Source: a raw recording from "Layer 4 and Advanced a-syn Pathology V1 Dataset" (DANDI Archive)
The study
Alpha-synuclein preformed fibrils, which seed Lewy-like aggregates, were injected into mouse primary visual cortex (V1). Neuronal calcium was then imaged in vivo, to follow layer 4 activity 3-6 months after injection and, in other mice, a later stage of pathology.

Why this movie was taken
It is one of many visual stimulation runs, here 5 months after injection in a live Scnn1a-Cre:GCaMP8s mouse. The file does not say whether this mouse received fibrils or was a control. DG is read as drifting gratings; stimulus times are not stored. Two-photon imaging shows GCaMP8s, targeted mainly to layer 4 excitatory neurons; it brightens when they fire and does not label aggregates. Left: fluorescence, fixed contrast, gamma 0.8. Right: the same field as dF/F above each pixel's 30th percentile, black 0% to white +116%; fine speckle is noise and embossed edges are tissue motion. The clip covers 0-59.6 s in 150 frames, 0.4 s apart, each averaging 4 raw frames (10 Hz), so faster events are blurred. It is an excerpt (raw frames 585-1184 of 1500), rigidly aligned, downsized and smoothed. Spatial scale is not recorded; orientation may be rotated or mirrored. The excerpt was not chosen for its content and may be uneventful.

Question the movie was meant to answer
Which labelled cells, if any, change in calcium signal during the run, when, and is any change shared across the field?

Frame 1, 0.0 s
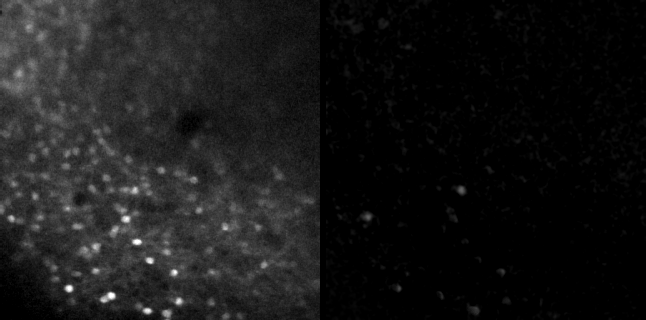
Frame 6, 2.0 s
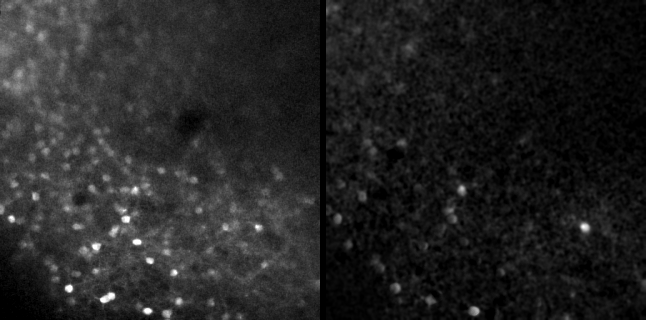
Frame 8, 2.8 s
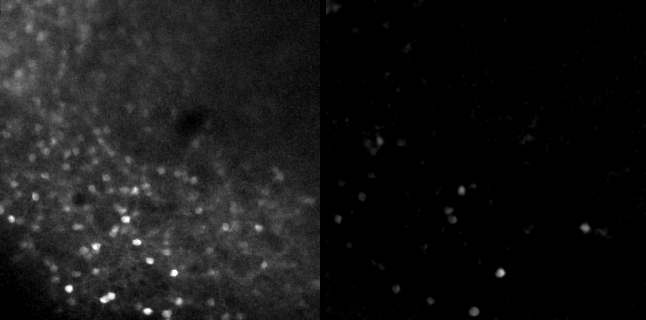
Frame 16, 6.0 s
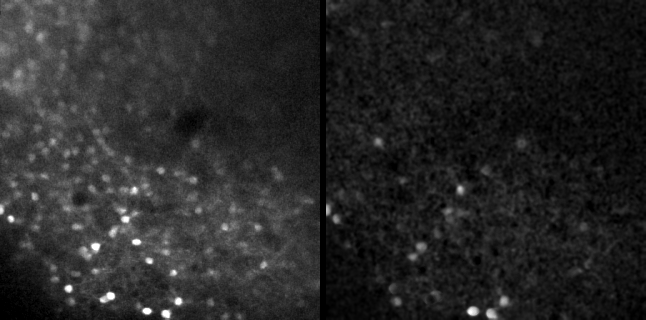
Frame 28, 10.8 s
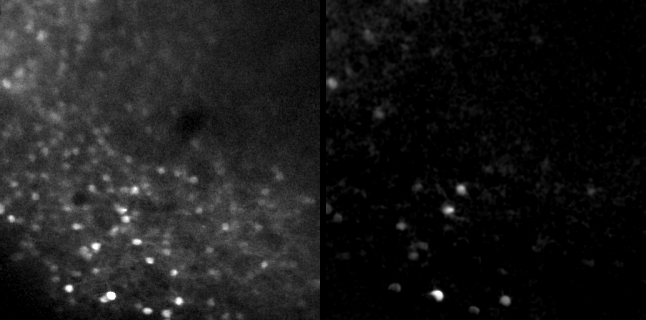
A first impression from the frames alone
Two spatially separate layer 4 groups seem to trade dominance on a tens-of-seconds scale. Seen: the central neuron, the cells below it and the outer-edge cells dominate much of 0-18.4 s. Upper-half and gap-side cells dominate much of about 20-53 s. The first set re-emerges at 57.6-59.6 s, when the upper-half pair is not clearly raised. The split is imperfect: the central neuron is weakly raised at 26.4-27.2 s, and lower-margin cells burst throughout. Inference: this could be slow ensemble or state switching on top of the cell-by-cell bursts, or slow axial drift that brings one set of somata into focus as the other leaves. The notes describe the handovers but not this longer pattern.

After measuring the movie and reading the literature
Some visual-cortex cells switch on together, without trading
In one minute of imaging in one mouse's visual cortex, seven nerve cells brightened and dimmed together in blocks of about 2 to 18 seconds, but the apparent take-over by a second group of four was no stronger than chance across all 89 active cells, and cells of both kinds were intermingled.

What fails comes first. The claim needs two opposed groups. Across all 89 active cells, strongly opposed pairs are no commoner than in time-shifted traces (4.0% against 5.7%), also after removing slow trend and motion. The averages of the seven first-set and four second-set cells correlate at -0.47, which slow unrelated traces reach about 18% of the time, and 0.01 after 20 s. Nearly every chosen cross pair is negative, 27 of 28, but those cells were chosen for that look. An apparent significance after regressing out neuropil vanished under a matched null. Opposing cells sit beside first-set cells, so the groups are not separate places. The axial, stimulus and behavioural tests could not be run properly.

What stands is narrower. The sequence the reader saw is in the pixels: the central neuron averages 55% above baseline before 18.5 s, 6% in the middle, 62% after 57.6 s, while a gap-side cell gives -3, 31 and -2%. Both sets are up at 25.6-31 s. All 21 pairs among the seven first-set cells are positive, mean 0.72. The best seven-cell set in this field is tighter than equally selected sets in shifted data, fewer than 1 in 300.

Could processing make it? Four-frame averaging blurs to 0.4 s and cannot by itself create a tens-of-seconds pattern; it hides fast structure. Results barely change without my re-alignment or across neuropil weights. Clipping at display white flattens some first-set cells (up to 27% of pixels), so their amplitudes are understated. The 60-s excerpt matters most: about four transitions make chance alignment easy. Focus drift is not excluded; sharpness tracked the central neuron at -0.6, although co-activity survived removing sharpness, neighbours differ in sign, and quiet spots barely changed.

The cause is untested. Slow common drive is my inference. A 0.25 Hz line suggests a 4-s stimulus cycle, longer than which the first set stays on; a recurrence near 31 s hints at grating order but not after correction. Running or arousal is equally possible.

Slow co-activity occurs in 5 of 5 other movies; opposed pairs are less consistent, clearly in excess in 3 of 5 after removing trend. With no identifiable controls, nothing can be tied to synuclein.

The record does not mention it, and no source paper was found. PMC6458908, opened, is nearest: slow, arousal-linked cells of both signs, with V1 cases cited. Nothing of a new kind is left.

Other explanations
1. Chance alignment of slow bursts chosen by eye. Best account of the trade itself (about 75%): A-B p=0.18, field opposition p=1, selection-matched p=0.45. For A's co-activity about 15%: the selection-matched null excludes it for the best set at p<1/300, but the seeded count is p=0.09.
2. Slow axial drift. For: sharpness correlates -0.6 with the central cell; vessel 2 contrast -0.40 with it, vessel 1 contrast -0.53 with the upper/gap cells. Texture test 0.218, inside the null (-0.08 to 0.275), but injected defocus gave only 0.23-0.25 at low doses, so it cannot exclude drift. Against: opposite-sign neighbours, staggered steps, quiet cells, and co-activity surviving removal of sharpness. About 10% as main cause; a contribution is possible.
3. Grating order. For: 0.25 Hz line; a population-pattern recurrence near 31-32 s, p=0.027 at 32 s but p=0.16 corrected over lags. Against: A spans several putative cycles. About 25%, contained in the best explanation.
4. Lateral motion: residual dx, dy v A -0.07, 0.08. Under 3%. Does not test running, since frames were pre-aligned.
5. Neuropil, averaging, clipping. See full_report. Neuropil is +0.46 with A and +0.26 with B, same sign. Under 5% for A's co-activity.

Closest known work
Nearest: PMC6458908 (opened by passages). In mouse medial prefrontal cortex many neurons oppose the population on slow but not fast timescales, largely following arousal; it states that V1 neurons coupling positively and negatively to arousal were reported by Vinck 2015 and Stringer 2018 (not opened). Same: tens-of-seconds shared activity. Differs: spikes, long recordings, pupil measured. Left as new here: only that slow co-activity is seen in Scnn1a layer 4 cells in this dataset, which is not a new kind of result.
PMC5766587 (opened by passages): two anticorrelated, spatially distinct slow ensembles in isolated somatosensory slices. Closest to the first reader's claim; the present data show neither significant opposition nor separation.
PMC5030095 (opened by passages): V1 layer 4 excitatory cells with locomotion, in darkness and during visual stimulation; makes running a plausible driver.
PMC8376248 (opened by passages): ensembles in V1 layer 2/3 at rest and with gratings; different layer.
PMC8643497 (opened by passages): alpha-synuclein fibril mice, more pairwise correlation during whisking in S1, none when stationary; different area and injection site.

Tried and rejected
Anticorrelated PCA factor: p=0.08. Spatial clustering: very weak. Opposition after removing neuropil/motion/time: apparent p=0.027, rejected with a matched null, p=0.69. Repeated grating sequence from pattern recurrence: 16 s p=0.42; 32 s p=0.027 single-lag, p=0.16 corrected. Texture focus test: underpowered by its own positive control. Field matching in the same mouse: failed. Regression on stimulus, running or pupil, z stack, and the other 900 raw frames: not available.

